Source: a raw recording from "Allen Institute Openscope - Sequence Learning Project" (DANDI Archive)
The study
Head-fixed mice on a running wheel passively watch three 2 s greyscale natural movie clips (A, B, C) while a multi-plane two-photon microscope images four visual cortical areas at two depths each. Random-order sessions come before and after training on the fixed sequence A-B-C. The study asks whether cortical neurons come to predict a learned sequence.

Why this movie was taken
It is one recording of many, not chosen for its content: a random-order session, 19 min in, after three recorded training sessions. Awake female mouse 688425 (Cux2-CreERT2;Camk2a-tTA;Ai93), lateromedial visual cortex (LM), 175 µm deep. GCaMP6f in upper-layer excitatory neurons brightens when a cell fires. Left: fluorescence, fixed contrast. Right: same field as dF/F against each pixel's clip median, 0% black to +72% white, so steady brightness cancels; flickering speckle is noise. 142 frames, 0-59.32 s, about 0.42 s apart, each averaging 4 raw frames; 1.21 µm per pixel. Motion-corrected by the authors, cropped, shrunk, smoothed; no bleaching correction. Onsets (s): A -1.2, 0.8, 16.8, 24.9, 40.9, 52.9, 56.9; B 10.8, 12.8, 22.9, 46.9, 48.9, 54.9; C 4.8, 6.8, 28.9, 30.9, 34.9, 38.9, 50.9, 58.9; otherwise grey. Running averages 6-15 cm/s per 3 s.

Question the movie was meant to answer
Which cells change brightness, when, and does this relate to the clips, grey screen or running?

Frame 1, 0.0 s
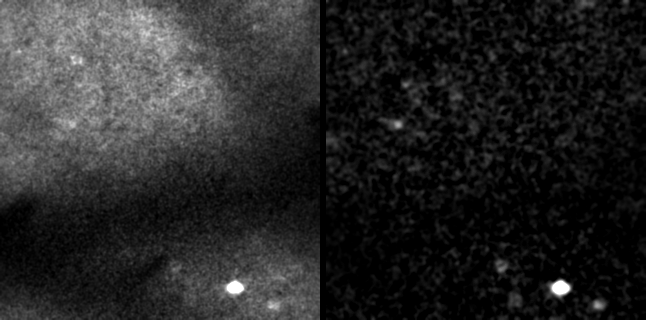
The system is a population of upper-layer excitatory neurons in LM, a higher visual area that receives much of its input from primary visual cortex. When one of these cells fires, calcium enters through voltage-gated channels and binds GCaMP6f. The sensor brightens quickly and fades over hundreds of milliseconds, so each flash is a smoothed report of a spike or burst. In other work, such cells fire sparsely, each preferring particular visual features, and running often changes their gain. The experiment asks whether firing follows clip content, grey screen, running or, after training on A-B-C, the learned order.

The mouse is running and is 1.2 s into clip A. Most of the population is silent or below detection, and only a few cells stand out. One soma is firing strongly enough to saturate both panels, so its true amplitude is hidden. A nearby neighbour and a weaker cell with a dim centre, probably its GCaMP-free nucleus, are modestly above their own medians, as is a small spot across the dark band. The diffuse glow there is mostly neuropil, and it cancels in dF/F. The dark band is probably the shadow of a surface blood vessel, which would hide cells beneath it. One frame cannot show whether clip A drives this firing; the repeat at 0.8 s offers a first test.

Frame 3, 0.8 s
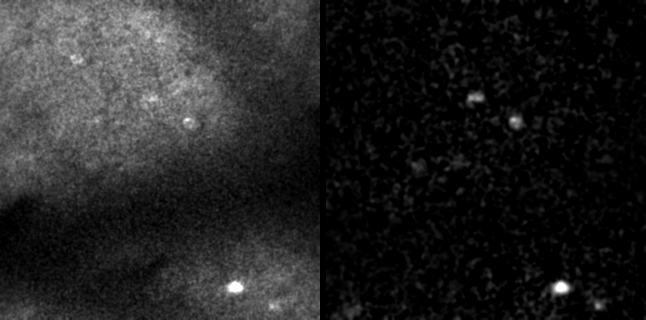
Activity passes from one small set of neurons to another as the first clip A ends and its repeat begins. The spot across the dark band fades by 0.4 s and is gone by 0.8 s, and the weak dim-centred cell has already dropped out by 0.4 s, fast enough to fit GCaMP6f decay after brief firing. Two previously quiet cells across the band then light up together, one as a clear ring of cytoplasmic sensor around a dark nucleus, so they are probably real somata.

They may be answering the last scenes of clip A, the cut back to its first scene, or neither; each frame averages about 0.4 s, too coarse to separate these. The saturated soma stays bright but its saturated area shrinks, suggesting that its calcium is beginning to fall. Its neighbour disappears at 0.4 s and returns weakly, so the two are not locked together. If clip content drove the earlier cells, they should reappear near 2.0 s.

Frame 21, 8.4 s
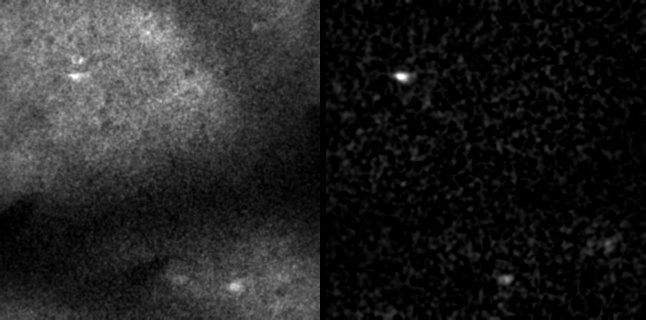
The population fires in brief sequences, and several cells already repeat with their clip. At 1.3 s, 0.5 s into the clip A repeat, the neighbour of the once-saturated soma saturates; it is fading at 1.7 s and gone by 2.1 s. Its glow at 0.0 s, 1.2 s into the first A, was probably the tail of the same response, so A's opening scenes are a likely driver. The old soma, in contrast, fades over about 3 s without firing afresh, so its burst may reflect internal state or chance. It stays visible by 4.6 s through resting sensor fluorescence.

Two small cells, one at the field's edge and one touching the steadily visible ring, brighten together at 2.9 s as A gives way to grey.

The two C clips then run through the same cells in order. A near-side soma fires at 5.0 and 7.2 s (0.2-0.4 s into C), a ring-shaped cell across the dark band at 5.9 and 8.0 s (1.1-1.2 s), and a cell beside the steady ring at 6.3 and 8.4 s (1.5-1.6 s). Another near-side cell is bright at 6.7 s, as the first C ends. C tuning is therefore likely; the C clips from 28.9 s offer a check.

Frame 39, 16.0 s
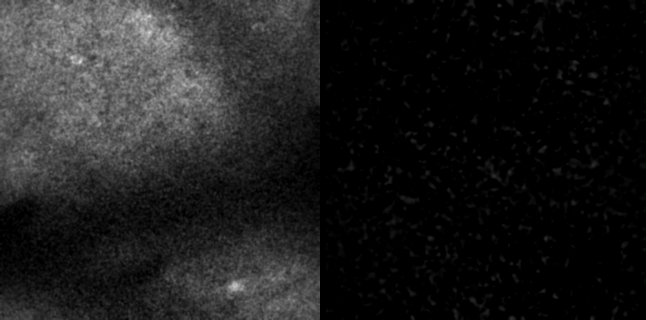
The population now produces its strongest firing since the start, much of it repeating within B, then falls almost silent. At 9.3 s, 0.5 s into grey, four cells across the dark band flash together. Two are the field-edge and ring-touching cells that fired at 2.9 s, so they have now followed the end of both A and C and may respond to the change to grey. The other two are those seen at 0.8 s. By 10.5-10.9 s two further cells flanking the steady ring are active, starting before B.

B then drives two steps twice. A cell near the region's margin, dark at 10.9 s, saturates at 11.4 s and again at 13.5 s, 0.6-0.7 s into each B; a thin process also brightens each time, probably a proximal dendrite filling with calcium. A separate neuron peaks at 13.0 s, just after the first B ends, and again at 14.7-15.1 s, 1.9 s into the second. The two probably prefer different B scenes; B at 22.9 s is the next test.

At 15.1 s, 0.3 s into grey, the field-edge and ring-touching cells flash again. By 16.0 s no cell stands out, and the background has dimmed by about 5%, as it did in the two earlier grey periods. Steady structures stay sharp and in place, so reduced neuropil activity is likelier than a focus shift.

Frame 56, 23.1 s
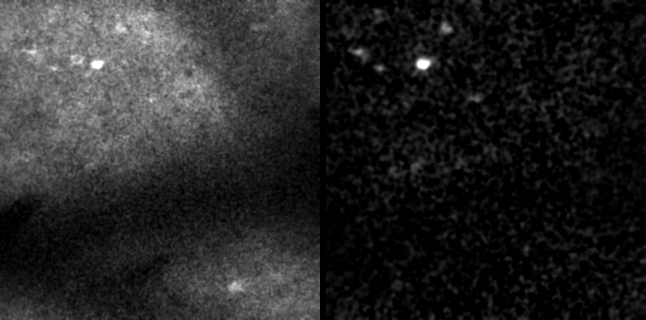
Firing comes in brief volleys separated by near-silence, and familiar cells carry them. At 17.2 s, 0.4 s into clip A, the neuron near the old soma saturates, as it did 0.5 s into the A repeat; another at the edge of the dark band joins it, as it did weakly then. Both are undetectable by 18.5 s. The old soma does not flare, so A is not its driver.

As A gives way to grey at 18.9 s, a neuron near the region's margin saturates. It also brightened when the first A ended, and at 9.3 s after C. By 19.4 s several cells join it, including, weakly, the field-edge and ring-touching pair. All have faded by 20.6 s. The margin neuron may answer A's last scenes, while the pair fits a response to the change to grey. No such volley follows 20.9 s, when grey simply continues, so a movie must probably end to trigger it.

In the second grey period, the two cells flanking the steady ring that fired before the earlier B become active again from 21.9 s, and one saturates by 22.7 s, before B starts. B cannot have triggered it, though it might have boosted it. Running remains a possible influence but cannot be matched to individual volleys.

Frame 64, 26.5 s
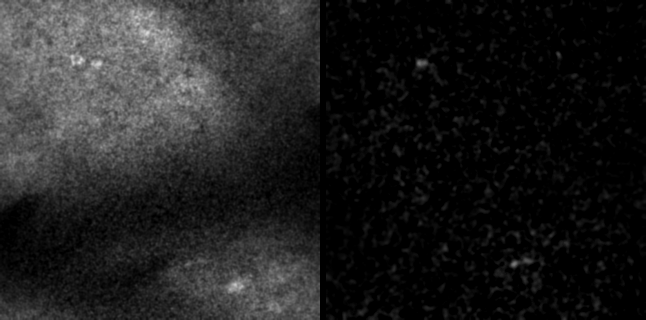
The population again follows clip content. At 23.6 s, 0.7 s into B, the neuron at the far region's margin fires strongly enough to saturate, and calcium also lights thin processes leaving its soma, probably proximal dendrites. It shrinks by 24.4 s and is weak by 24.8 s, when the late-B neuron saturates, 1.9 s into the clip. The same two cells took the same steps in both earlier B clips, so they very probably respond to different B scenes.

At 25.2 s, 0.3 s into A, the neuron near the old soma saturates for the third A clip, after 1.3 and 17.2 s, and is almost gone by 26.1 s. It has now fired after A, after grey and after B, so the preceding stimulus matters less than A's opening. By contrast, the cell beside the steady ring, active before B, stays saturated through most of B and fades slowly, so it probably kept firing. B at 46.9 s and A at 40.9 s can test these matches.

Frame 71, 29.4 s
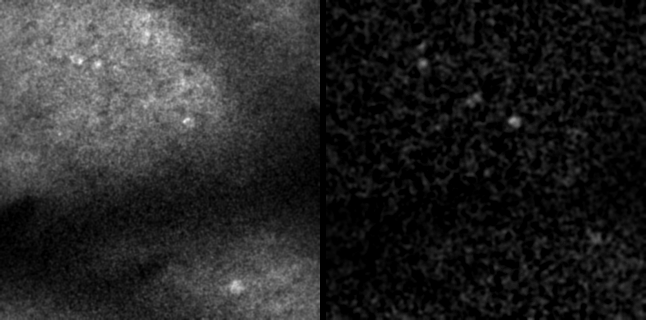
The population quiets in grey, then firing picks up as C returns. At 26.9-27.3 s the field-edge and ring-touching cells and the late-A margin neuron all brighten, but only faintly, so the response to A giving way to grey recurs at reduced strength rather than failing. The cell beside the steady ring brightens afresh at 26.9 s and stays active through grey into C, so its firing persists across clip boundaries. A thin process near the old soma, probably a dendrite, is active around A's end and undetectable by 27.3 s.

A near-side soma flashes at 29.0 s and is fainter by 29.4 s. It fired at the start of both earlier C clips, so this is probably a third answer to C's onset; each frame averages about 0.4 s, so the 0.1 s lag is not exact. The late-A margin neuron then brightens at 29.4 s, 0.5 s into C, so A is not its only trigger. The background falls about 5% in grey and rises across the field by 29.4 s while steady structures stay in focus, which fits neuropil activity rising with the movie. C at 30.9 s offers a prompt repeat.

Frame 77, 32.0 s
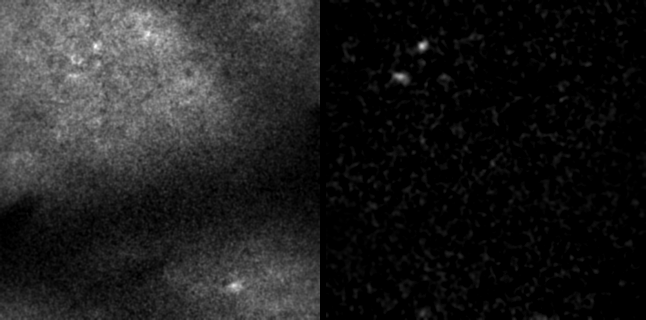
Two neurons across the dark band strengthen the case for following clip C. In the C that began at 28.9 s, one soma beside the steady ring saturates at 29.9 s, 1.0 s into the clip. A second, on the ring's other side, goes from weak to saturated by 30.3 s. Both are undetectable by 31.1 s, yet when C repeats the first returns at 31.6 s and both are bright at 32.0 s, 1.1 s in. The second sits where a cell fired at 6.3 and 8.4 s in the first two C clips; the first was weak or absent then. The first cell's weaker repeat could be adaptation or trial variability.

The margin cell that brightened at 29.4 s is gone by 29.9 s and does not reappear in the repeat, so C is not its reliable driver. Around the clip boundary, two near-side neurons fire at 30.7 s, late in C, and one of them fired at the end of both earlier C clips. Another near-side soma follows at 31.1 s, its fourth flash at a C onset. This near-side firing is therefore probably clip-locked. The background dims while C plays on, so any visually driven neuropil signal is not sustained throughout the clip. C at 34.9 and 38.9 s, each after grey, can test the pair.

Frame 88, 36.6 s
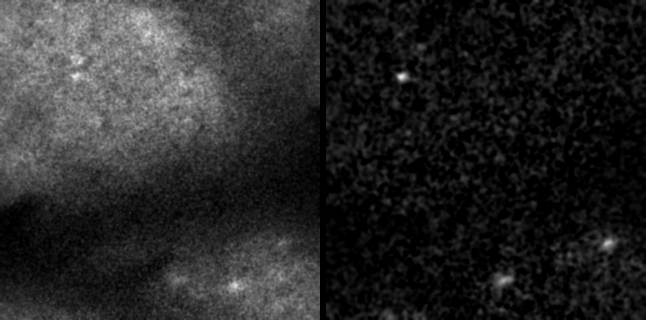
Clip C drives its cells yet again, strengthening the case that this small ensemble follows movie content. In the repeat the second of the ring-flanking pair peaks at 32.4 s, and two near-side neurons are active together at 32.8 s, 1.9 s into C, as they were at 30.7 s. At 33.2 s, 0.3 s into grey, the field-edge cell flashes, as it has after earlier clips, while its ring-touching partner is barely above noise. No cell then stands out from 33.7 to 34.5 s.

The near-side C-onset soma brightens at 35.3 s. The first of the ring-flanking pair saturates at 35.8 s, 0.9 s into C; both are strongly active at 36.2 s, and by 36.6 s the first is faint while its partner stays bright. This staggered order suggests that they prefer neighbouring scenes. The stronger first response after grey than in the immediate repeat fits recovery from adaptation, though trial variability could explain it. By 36.6 s the two near-side neurons are active again, 1.7 s into C, so they probably share a preference for its last scenes. The background is low in grey and rises during this C, fitting visually driven neuropil; running could also contribute.

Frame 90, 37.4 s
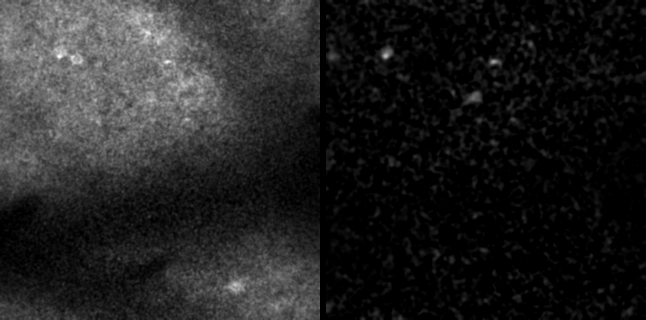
The population hands over from C-driven neurons to cells that respond when a movie gives way to grey. By 37.0 s, about 0.1 s after the clip ends, the ring's C-responsive partner and one of the two near-side neurons are undetectable or barely above noise in dF/F, and the other near-side neuron is fading. That fast loss fits GCaMP6f decay after firing tied to C's late scenes.

Meanwhile the cell touching the steady ring and one at the field's edge become bright together; the first stays moderately so at 37.4 s. The same pair has brightened at the start of every earlier grey that followed a clip, whether A, B or C, and not when grey continued at 20.9 s. They therefore probably respond to the disappearance of the movie, such as the loss of contrast or a luminance change, rather than to C's scenes; each frame averages about 0.4 s, so the nominal 0.1 s does not exclude this. Two more neurons across the band appear at 37.4 s, one of which also flashed 0.5 s into grey at 9.3 and 19.4 s. The C at 38.9 s runs straight into A, so silence of the pair near 41 s would favour grey as the trigger.

The background dims across the field after C ends, consistent with less visually driven neuropil activity.

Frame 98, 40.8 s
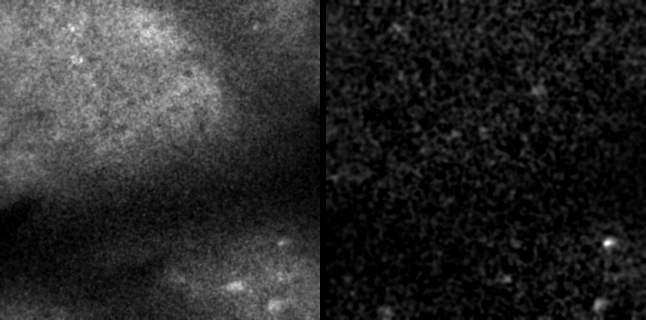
Clip C re-engages its cells in the usual order. The grey-period activity dies out first: the cell touching the steady ring is lost by 37.9 s, and no cell stands out at 38.7 s. At 39.1 s, 0.2 s into C, the near-side C-onset soma flashes, as it has in every C so far, and has faded by 39.5 s.

At 40.0 s, 1.1 s into C, the first of the ring-flanking pair is active, while the ring-shaped cell seen at 5.9 and 8.0 s saturates after responding weakly or not at all in the three intervening C clips. Its tuning to C is therefore real but unreliable. The later member of the pair saturates at 40.4 s and is nearly undetectable 0.4 s later. The two near-side late-C neurons follow, one at 40.4 s and the other at 40.8 s, 1.9 s in.

A further near-side soma, the one that answers A's opening, is already moderately bright at 40.8 s. A begins only at 40.9 s, but the frame averages 0.4 s and may include its first moments. The background brightens across the field as C plays, fitting visually driven neuropil, though running could contribute.

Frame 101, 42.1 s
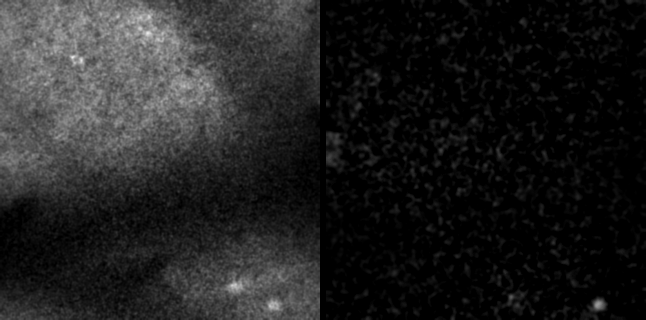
The near-side neuron near the old soma dominates as C gives way to A, and its timing fits A's opening scenes. It saturates at 41.2 s, 0.3 s into A, close to the phase at which it saturated in the three previous A clips. It was already moderately active at 40.8 s, but it had stayed dark late in every earlier C, so an added late-C response is unlikely. It stays saturated at 41.7 s and has only partly decayed by 42.1 s, longer than its earlier flashes. The late-C near-side neuron fades at 41.2 s and is faint by 41.7 s, as C-linked firing should be. A at 52.9 s follows C and at 56.9 s follows B, which could test these inputs again.

Neither the ring-touching cell nor the field-edge cell fires as C runs into A. Both fired when C gave way to grey, so the change to grey, rather than C's end, is probably their trigger. Another near-side cell brightens at 41.7 s, 0.8 s into A, as it did weakly 0.9 s into A at 17.7 s.

The background peaks at 41.2 s, about 8% above its median in the far region and 15% in the near one, then falls below it by 42.1-42.5 s although A continues. A brief wave of neuropil activity, perhaps from arousal or adaptation, fits better than steady visual drive.

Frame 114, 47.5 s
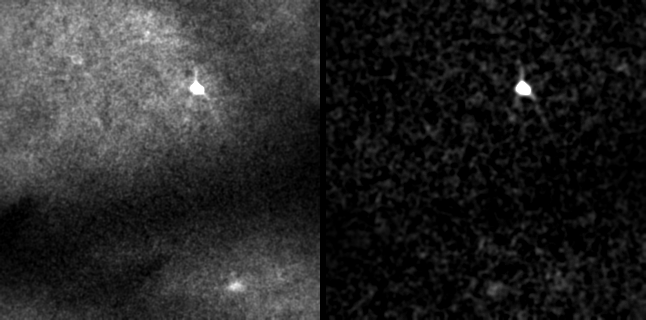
The far-region margin neuron very probably answers the same early scene of clip B for the fourth time. At 47.5 s, 0.6 s into B, its soma saturates and calcium again fills two thin processes, probably proximal dendrites. It was dark at 46.7 and 47.1 s, so B probably triggered it. The repeat at 48.9 s tests adaptation; B at 54.9 s follows A, as in the trained order.

Before this, the near-side A neuron is nearly gone by 42.9 s. As A gives way to grey, the late-A neuron near the margin brightens and peaks at 43.3 s, as it did when A ended at 18.9 s; the field-edge and ring-touching cells join it more weakly, their usual response to grey after a clip. All are silent by 43.8 s.

At 44.6 s, 1.7 s into grey, the old soma brightens beside a saturated thin process, probably a dendrite of it or a neighbour. Other fine processes light up on the near side only, while the far background stays low and structures stay sharp, so dendritic calcium is likelier than a focus shift. The soma fades gradually to 46.7 s, and its firing in grey supports a clip-independent trigger. The background rises again with B, fitting visually driven neuropil, though running could contribute.

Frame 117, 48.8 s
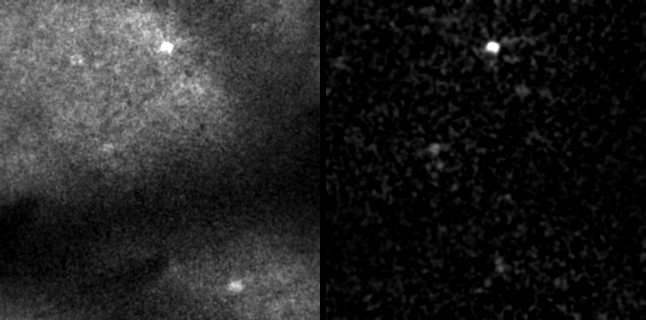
The two-step sequence of B responses appears for the fourth time, as firing passes between neurons that seem to prefer different scenes of the clip. The margin neuron stays saturated at 48.0 s, but its processes have already dimmed into the background. This fits the faster calcium clearance expected in thin dendrites, with their high surface-to-volume ratio, although their weaker signal would also reach noise sooner. Its soma fades by 48.4 s and is barely above noise at 48.8 s.

The late-B neuron, dark at 48.4 s, then saturates at 48.8 s, 1.9 s into B. A second neuron took over at about this phase in all three earlier B clips, at the same position, so a late-scene preference is very likely.

A cell at the near-side edge brightens at 48.0-48.4 s and is gone by 48.8 s; it also fired 1.1-1.5 s into each earlier B, so it probably prefers a middle scene. One of two weaker spots near the dark band at 48.8 s also appeared at 13.0 and 24.8 s, late in B. The cell beside the steady ring brightens at 48.4 s as well, but its long firing across earlier clips leaves its link to B uncertain. The repeat starting at 48.9 s tests these cells.

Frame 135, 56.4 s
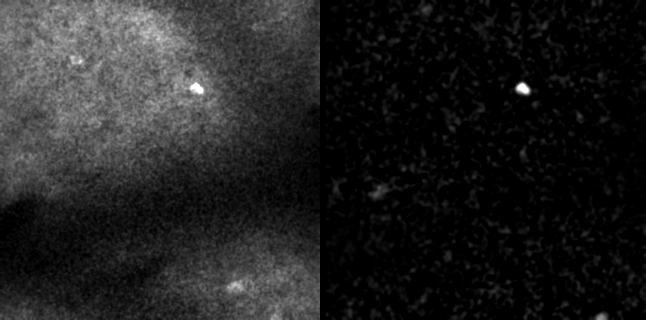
The same small ensembles return with both B and C, strengthening the case that these neurons encode movie scenes. The margin neuron brightens at 49.2 s, 0.3 s into the B repeat, and saturates by 49.6 s, so adaptation does not silence it. It saturates again at 55.5 s, 0.6 s into B after A, and the near-side edge cell follows near 1.1-1.6 s both times. The late-B neuron saturates at 50.9 s, as the repeat ends, and leftover calcium lasts into C.

In C, the first of the ring-flanking pair saturates at 51.7 s, 0.8 s in, both are bright at 52.2 s, and the second is still bright with the two near-side late-C neurons at 52.6 s.

Clip A from 52.9 s breaks one pattern: its opening-scene neuron stays dark at 53.0 and 53.4 s, although the weak cell at the dark band's edge still responds. It fired when A followed C at 41 s, so the preceding clip alone cannot explain this; trial variability or internal state may. The late-A neuron then saturates at 54.7 s, 1.8 s into A, and is still bright at 55.1 s beside the faint margin neuron, 0.2 s into B. That margin neuron was dark at 54.7 s and rose about as early in the B repeat, so an onset response explains it without anticipation.

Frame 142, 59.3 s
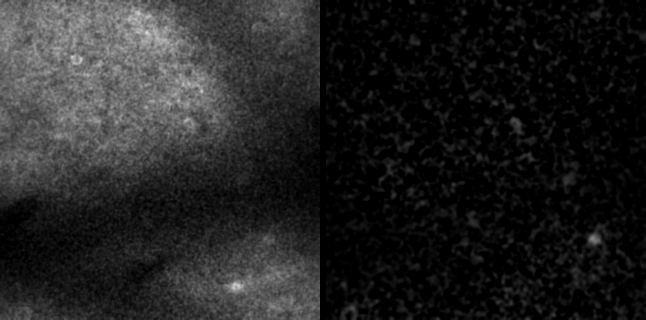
Clip A re-engages its opening-scene neuron for the fifth time in the recording, after it failed at 53 s. The near-side soma by the old soma saturates at 57.2 s, 0.3 s into A, and is weak by 58.1 s. It has now answered A after A, grey, B and C, so the preceding clip is not its main driver, and its one failure shows that the response is not guaranteed. A second near-side cell brightens at 57.6 s, 0.7 s into A, as it did at 17.7 and 41.7 s.

The earlier B response winds down as before. The margin neuron fades but is still active 0.3 s into A, while the late-B neuron brightens weakly at 56.8 s, 1.9 s into B, its usual phase.

All cells fall silent by 58.5 s with A still playing. Near 58.9 s the late-A neuron across the band flashes, as it did when A ended at 0.8, 18.9, 42.9 and 54.7 s, so A's last scenes are the likeliest cause and anticipation of C is not needed. The near-side C-onset soma builds from faint to moderate by 59.3 s, as at earlier C onsets. The recording ends before the C pair's usual phase. Scene preference is well supported, but prediction and running effects remain unresolved.

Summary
Upper-layer excitatory neurons in LM fire sparsely, and small groups respond to particular movie scenes or to the change from movie to grey. Spiking lets calcium in and GCaMP6f brightens, usually fading within a second. Quiet cells may still fire isolated spikes, which population imaging of such mice often misses (PMC8060029).

Structure emerged with repeats. A near-side neuron saturated 0.3-0.5 s into A at 1.3, 17.2, 25.2, 41.2 and 57.2 s but failed at 53 s. A far-region margin neuron fired early in all six B clips and another took over as each ended, weakly in the last. In C, a near-side soma marked the onset, two cells beside the steady ring fired in order, and two near-side cells marked the ending. A late-A neuron fired as most A clips ended, and sometimes elsewhere. The old soma's bursts at 0.0 and 44.6 s had no link to the clips. Cell identities are judged by position.

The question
Largely answered for clips. Margin B cell: 11.4, 13.5, 23.6, 47.5, 49.6, 55.5 s. Late-B cell: 13.0, 14.7, 24.8, 48.8, 50.9, 56.8 s. C pair: both members in the last five C clips whose usual phase was recorded, the second in all seven. Shuffling the stimulus order rarely reproduced such locking (about 1 in 1000). Cells at matching positions in the same animal and area the day before, during A-B-C training, kept these phases: the margin cell in all nine B clips and the pair in all ten C clips. The A cell fired in only one of ten there.

Grey has a consistent effect. A field-edge and a ring-touching cell brightened, sometimes faintly, at all eight changes from a clip to grey, but not together when clip followed clip or when grey continued. This fits a response to movie offset. The background also averaged about 4-5% lower in grey, falling over about a second without loss of focus, consistent with less neuropil activity.

Total activity did not follow running (rank correlation 0.1 over 3 s bins), but the mouse ran throughout, so running is not excluded. Prediction is untested: the full A-B-C order never occurs here, and early firing at 55.1 and 58.9 s fits B onset and late A.

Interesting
1. Thin processes brighten with the margin neuron's soma (11.4, 13.5, 23.6, 47.5 s) and dim sooner. Spikes probably invade its proximal dendrites, where calcium may clear quickly. I am fairly sure they are dendrites, less sure of the kinetics, because the soma is saturated. Faster imaging at higher magnification, with a structural marker, would test this.

2. The old soma glows steadily, without the dark nucleus of the ring cell, and its flare at 0.0 s took about 3 s to fade. Sensor in the nucleus accompanies altered calcium handling in cultured neurons (PMC5904127); focal depth could also hide the nucleus. This is a guess. A z-stack, nuclear label and later histology would help.

3. A cell beside the ring began firing in grey before B at 10.9 and 22.3 s, saturated by 22.7 s, and brightened again in grey and C (26.9 s onward). It also fired late in B at 48.4 and 50.5 s. This could reflect internal state or recurrent input added to a weak B preference. Confidence is moderate that its activity crosses clip boundaries, low about the cause. Full-session traces compared with pupil and running would test it.

